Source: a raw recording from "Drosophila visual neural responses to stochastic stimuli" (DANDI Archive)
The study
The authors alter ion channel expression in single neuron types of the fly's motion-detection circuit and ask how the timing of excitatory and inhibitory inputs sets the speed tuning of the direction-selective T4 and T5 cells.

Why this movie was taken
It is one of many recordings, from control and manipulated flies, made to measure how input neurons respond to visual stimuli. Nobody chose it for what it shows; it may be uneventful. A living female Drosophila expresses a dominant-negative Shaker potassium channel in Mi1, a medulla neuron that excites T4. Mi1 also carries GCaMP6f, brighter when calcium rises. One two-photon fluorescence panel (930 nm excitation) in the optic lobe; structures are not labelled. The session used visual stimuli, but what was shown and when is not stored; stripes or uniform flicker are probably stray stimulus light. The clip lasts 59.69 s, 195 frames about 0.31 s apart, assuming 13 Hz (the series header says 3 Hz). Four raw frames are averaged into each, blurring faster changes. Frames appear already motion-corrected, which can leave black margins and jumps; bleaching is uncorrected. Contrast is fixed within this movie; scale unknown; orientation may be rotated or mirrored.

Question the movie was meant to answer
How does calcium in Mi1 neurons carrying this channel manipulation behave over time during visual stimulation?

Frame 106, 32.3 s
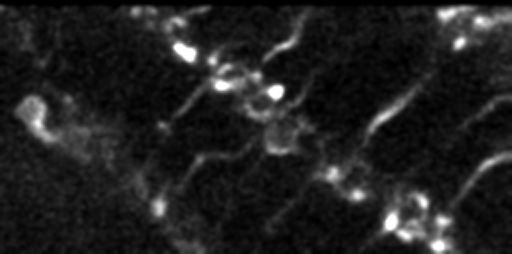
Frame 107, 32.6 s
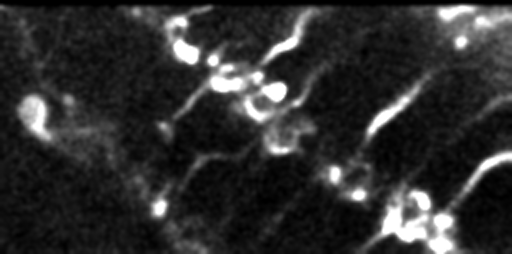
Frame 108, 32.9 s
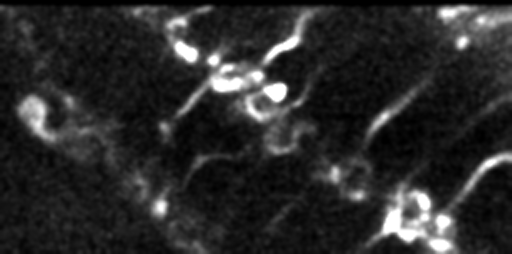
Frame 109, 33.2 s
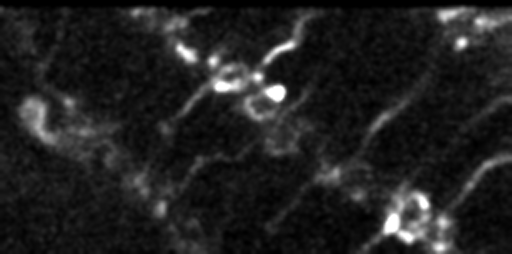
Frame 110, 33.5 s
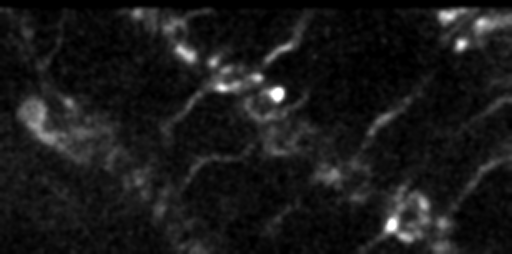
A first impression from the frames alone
A single multi-column calcium rise among otherwise column-by-column activity. Seen: from 32.3 s arbors that had fired separately, or not at all, brighten together, are brightest at 32.6 s and are nearly recovered by 34.2 s. It happens once in about a minute and is not repeated at the same point of other stripe cycles. Known: Mi1 receptive fields span roughly one column, so synchrony needs input covering many columns. Inference: a wide light increment that the stripes do not mark, a behavioural-state or neuromodulatory signal, or shared excitability made easier by weakened Shaker current. The clip cannot choose between these.

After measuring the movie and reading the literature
One synchronous calcium burst in visually unresponsive Mi1 cells
In one fly with a weakened potassium channel in its Mi1 visual neurons, cells that were otherwise ignoring a flickering screen and firing a column or two at a time all lit up together once for about a second, during a dark-to-bright turn of the flicker, although seven similar turns in the same minute did nothing.

The test that weakens my first reading comes first. The flicker shown here can be recovered from stray light, and the same sequence runs in three other movies. At the event the light went dark for two frames, then bright for about five, and Mi1 was raised over those frames. So the burst coincides with a light step. In the aligned movies one of three rises strongly then and two rise ordinarily. Stimulus logs would be needed to settle it.

What is seen is clear. Mi1 cells each serve about one visual column. In this fly, carrying a dominant-negative Shaker channel in Mi1, activity is sparse, mostly one column at a time, with two coinciding once (frame 158). At 32.6 s 18 of 20 regions are active, against at most 4 elsewhere in the minute and 7 in 5,000 shuffles. Outer neurites rise by up to 8-fold and recovery takes about 1.5 s. Two inner axons and the diffuse region stay flat. No pixel dims and the residual shift is steady during the rise, so a focus change is unlikely. Four-frame averaging could hide a sequence shorter than about 0.3 s, but not create the burst.

What is unusual is the background. In four of five other movies, controls and manipulated flies alike, Mi1 follows the flicker; in this one 0 of 158 tiles do, against 32-92%. One further manipulated movie also fails to follow it, without a burst. Within this movie seven of seven other dark-to-bright steps of comparable size gave 0.09 dF/F or less, against about 1.4 at the event. Light alone therefore does not predict the burst, but it may have triggered it. I put a cause other than the light at about 55% and visual drive at about 35%.

Population-wide rises as such are ordinary: a control fly reaches 1.53 dF/F, more than the 1.40 here, repeating about every 10 s. The first reader's observation stands with the exceptions named. Of its interpretations, a light increment is now partly supported by timing; behaviour, modulation and excitability are untested, as is a failing preparation, which would also explain the lost visual response. None of the three other manipulated recordings shows such a burst, so no genotype effect can be claimed from one event in one fly.

The linked paper could not be read; its record says nothing about such events. The nearest opened papers describe Mi1 responses to full-field flashes (PMC13211874) and movement-linked activity reaching the optic lobe (PMC10168698). What remains new is one collective burst in Mi1 cells otherwise ignoring the flicker. The useful check is to scan full recordings against stimulus logs and ask whether such bursts recur at the same stimulus moment.

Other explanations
1. Visual drive, about 35%: the light step triggers the burst, alone or by a threshold, or on a transient return of sensitivity. For: timing coincides with a step in the top 5% or so of this movie's steps (6 of 182 frames higher), and 1 of 3 aligned movies rises strongly. Against: 7 of 7 comparable steps fail here; 2 of 3 aligned movies respond only ordinarily. Frame averaging limits how well steps match. 
2. Axial shift or brain movement, about 5%. For: larger frame-to-frame shifts at fr 109-115. Against: nothing dims, shifts steady during the rise, decays differ, two axons flat. 
3. Laser, gain or display change, below 2%. Against: two backgrounds and two axons flat. 
Within the 55% (not separable here): 
4. Failing preparation, about 20%. For: locking is lost here but present in the same fly's other recording. Against: recovery in about 1.5 s, baseline and local events continue. 
5. Behaviour or neuromodulation, about 20%. For: movement-linked optic-lobe activity in print. Against: no behaviour recorded; shift jitter not raised before the event. 
6. Shaker-specific synchrony, about 10%. Against: 0 of 3 other manipulated recordings (two flies and this fly's second recording) show it.

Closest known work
PMC13211874 (opened in passages), nearest by cell: Mi1 GCaMP6f responds to full-field flashes with a transient then a plateau, shaped by C2. Same: cell, indicator, broad responses to wide light. Differs: stimulus-evoked; no isolated burst in passages read. 
PMC10168698 (opened in passages), nearest by mechanism: walking-linked global activity in the adult fly brain including optic lobe, present with eyes covered. Differs: no Mi1 columns, and no behaviour is recorded here. 
PMC9651947 (opened in passages): walking and saccade gain changes in visual projection neurons; suppressive, downstream. 
PMC12062127 (opened in passages): synchronous spontaneous transients through Innexin 7 in cultured antennal-lobe neurons. Differs: other cells, culture. 
PMC7485980 (opened in passages): serotonin raises basal L2 calcium; a receptor line labels Mi1-like cells. 
PMC6709211 (not opened, search opening only): Shaker in giant-fibre conduction. 
Left as new: one burst across imaged Mi1 columns in a recording that otherwise ignores the flicker.

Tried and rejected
Tested and not sufficient: axial shift, gain change, chance overlap (shuffle), clipping as the cause of synchrony (unsaturated regions show it). Bleed-through as the cause of locking in other movies: locking survives with stray light from far pixels and lag 0 controlled. 
Results against my reading: the light-step coincidence and the strong rise in 15983022; larger population rises in a control; non-locking also in 15982382; in the main movie 3 of 21 regions correlate weakly with lagged stray light at p of about 0.05 or less (A r 0.19, far-corner cluster 0.16, diffuse -0.15), when about 1 is expected. 
Limits: the aligned-sequence match is poor in some main epochs (r 0.09 and 0.00 in two of six), and the step features were chosen after seeing the event. The tile detector is hard to pass where stimulus activity inflates baseline noise; stimulus-regressed residuals were also used (20.6 z here; 2.5-5.6 in the four locked movies, 3.0 in 15982382). No spatial order was resolved. 
Averaging: four raw frames per frame could blur a short sequence into apparent synchrony within about 0.3 s, but could not create a rise lasting 4-5 frames. Fixed contrast clips peaks. The one-minute excerpt limits the event rate to one observation.

